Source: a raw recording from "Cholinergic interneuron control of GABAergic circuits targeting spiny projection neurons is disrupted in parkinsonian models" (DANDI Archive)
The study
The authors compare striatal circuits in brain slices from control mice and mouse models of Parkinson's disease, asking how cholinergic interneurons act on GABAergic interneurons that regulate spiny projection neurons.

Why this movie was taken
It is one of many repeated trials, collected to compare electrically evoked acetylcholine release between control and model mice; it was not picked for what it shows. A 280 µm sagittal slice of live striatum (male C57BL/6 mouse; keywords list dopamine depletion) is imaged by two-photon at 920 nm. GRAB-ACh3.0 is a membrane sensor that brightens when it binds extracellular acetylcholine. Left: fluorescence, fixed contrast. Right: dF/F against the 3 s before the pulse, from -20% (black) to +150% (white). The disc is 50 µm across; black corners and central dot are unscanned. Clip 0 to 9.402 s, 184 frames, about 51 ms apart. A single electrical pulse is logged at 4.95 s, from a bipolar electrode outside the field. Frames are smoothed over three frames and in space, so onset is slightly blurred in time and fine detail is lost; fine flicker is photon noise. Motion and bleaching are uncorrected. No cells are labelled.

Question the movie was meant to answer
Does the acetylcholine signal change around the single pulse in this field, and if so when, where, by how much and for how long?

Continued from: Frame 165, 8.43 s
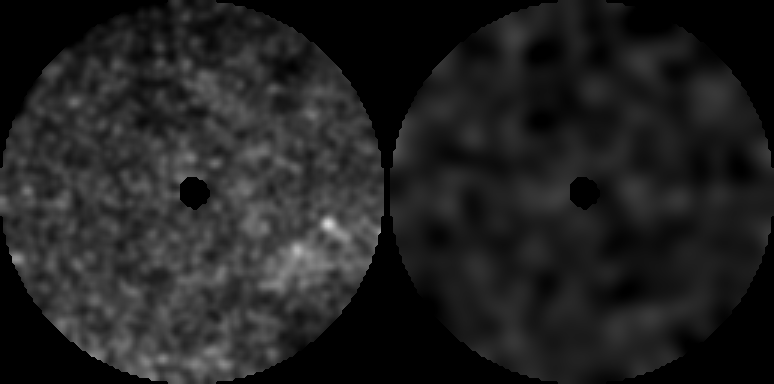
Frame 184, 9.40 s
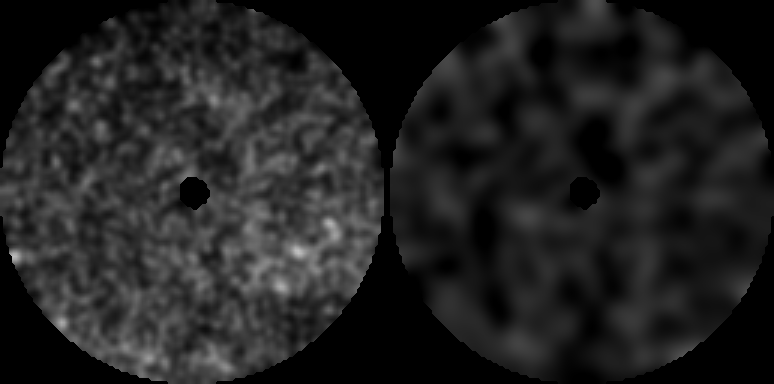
Acetylcholine stays at its pre-pulse level to the end of the clip, about 4.5 s after the pulse, with no late release or field-wide undershoot. A patch reaching roughly 20% dF/F at 8.73 s is gone by 8.94 s. Dips keep returning beside the unscanned centre from 8.84 s, but they change shape and side and the rest of the neuropil does not follow, so noise or sparse sampling at that border explains them better than an interneuron pause. The last frame's stronger mottling probably reflects fewer frames to average at the clip's end.

In this field, then, one pulse evoked a single, nearly field-wide acetylcholine transient: about 75% dF/F on average and 65-90% over the middle half of the field within about 0.1 s, half gone by 0.3 s and near baseline by 0.7-1.1 s. The fall was close to exponential, with a time constant of about 0.24 s. That fits synchronous axonal release followed by diffusion, hydrolysis and sensor unbinding. One trial cannot show whether the disease model alters release or clearance.

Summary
Cholinergic interneurons supply most striatal acetylcholine through dense local axons. Diffusion and acetylcholinesterase clear it, while autoreceptors and dopamine restrain its release. From 0 to 4.73 s, acetylcholine showed no resolvable event, only a slow dimming of about 1% per second that is probably bleaching; sparse tonic release could be hidden. The pulse at 4.95 s probably fired many axons together. GRAB-ACh3.0 began to brighten centrally at 4.88 s, because averaging blends in the next frame, and nearly the whole field responded by 4.98 s. Mean dF/F was 65% at 4.98 s and peaked near 75% at 5.03 s. The centre led the rim by about a frame, probably through scan order, since control and model recordings with the same pulse time also start at the centre. The signal then fell on both sides of the field together, averaging 54% at 5.14 s, 34% at 5.24 s and 12% at 5.45 s, close to an exponential with a time constant of about 0.24 s. It was indistinguishable from baseline by about 6.06 s and stayed there to 9.40 s. Brief release, diffusion, hydrolysis and sensor unbinding would explain this course, but the movie cannot separate them. Inhibiting acetylcholinesterase prolongs such signals in other striatal slices (PMC13449880), so clearance probably shapes the decay. Fixed landmarks argue against movement as the cause.

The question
Yes: acetylcholine signal rises around the pulse, and this movie answers that clearly for this trial. The 4.88-5.03 s frames show the rise, 5.09-5.65 s the decay and 6.06-9.40 s the recovery. Nearly the whole field responds, by about 75% on average and 65-90% over its middle half, with one flank and one patch above 110% and two weak zones at about 25-45%. The response halves by about 0.3 s after the pulse and stays above noise for roughly 0.6-0.8 s. Exact onset, rise speed and local peaks are answered only partly, because averaging and noise blur them and the display ceiling clips one thin margin. One trial cannot show a disease effect: peak field averages were about 70% and 96% in two control recordings and 24% to 87% in three model recordings including this one. Fluorescence does not give acetylcholine concentration.

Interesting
1. One flank and a patch between it and the centre responded most. The flank rests about a fifth dimmer than the field, which enlarges dF/F, but its absolute rise is also nearly a third larger. The patch, at ordinary resting brightness, rose about twice as much as the field and kept its lead from 4.93 to 5.19 s. Varicosities or responsive membrane may be denser there. Confidence is moderate that the differences are real and low about their cause. Average the repeated trials, recentre the field, apply saturating acetylcholine and stain for VAChT.

2. Fractional response did not follow resting brightness. Sensor-rich neuropil responded about as much as the field average. Two zones roughly 11-13 µm across responded about half as much; one is dim at rest, but the one bordering the rich neuropil is largely of average brightness. They may be somata or fibre bundles, or contain fluorescence that does not report extracellular acetylcholine. I am fairly sure of the pattern, unsure of its cause. Cell labelling and saturating acetylcholine would help.

3. No field-wide undershoot or rebound followed, although cholinergic interneurons can pause and rebound in other work. The pulse may not have synchronised their firing enough, or sensor sensitivity may hide it. I am fairly sure no large event occurred, but not that interneurons kept firing. Combine cell-attached recording with imaging, and test release recovery with paired pulses.

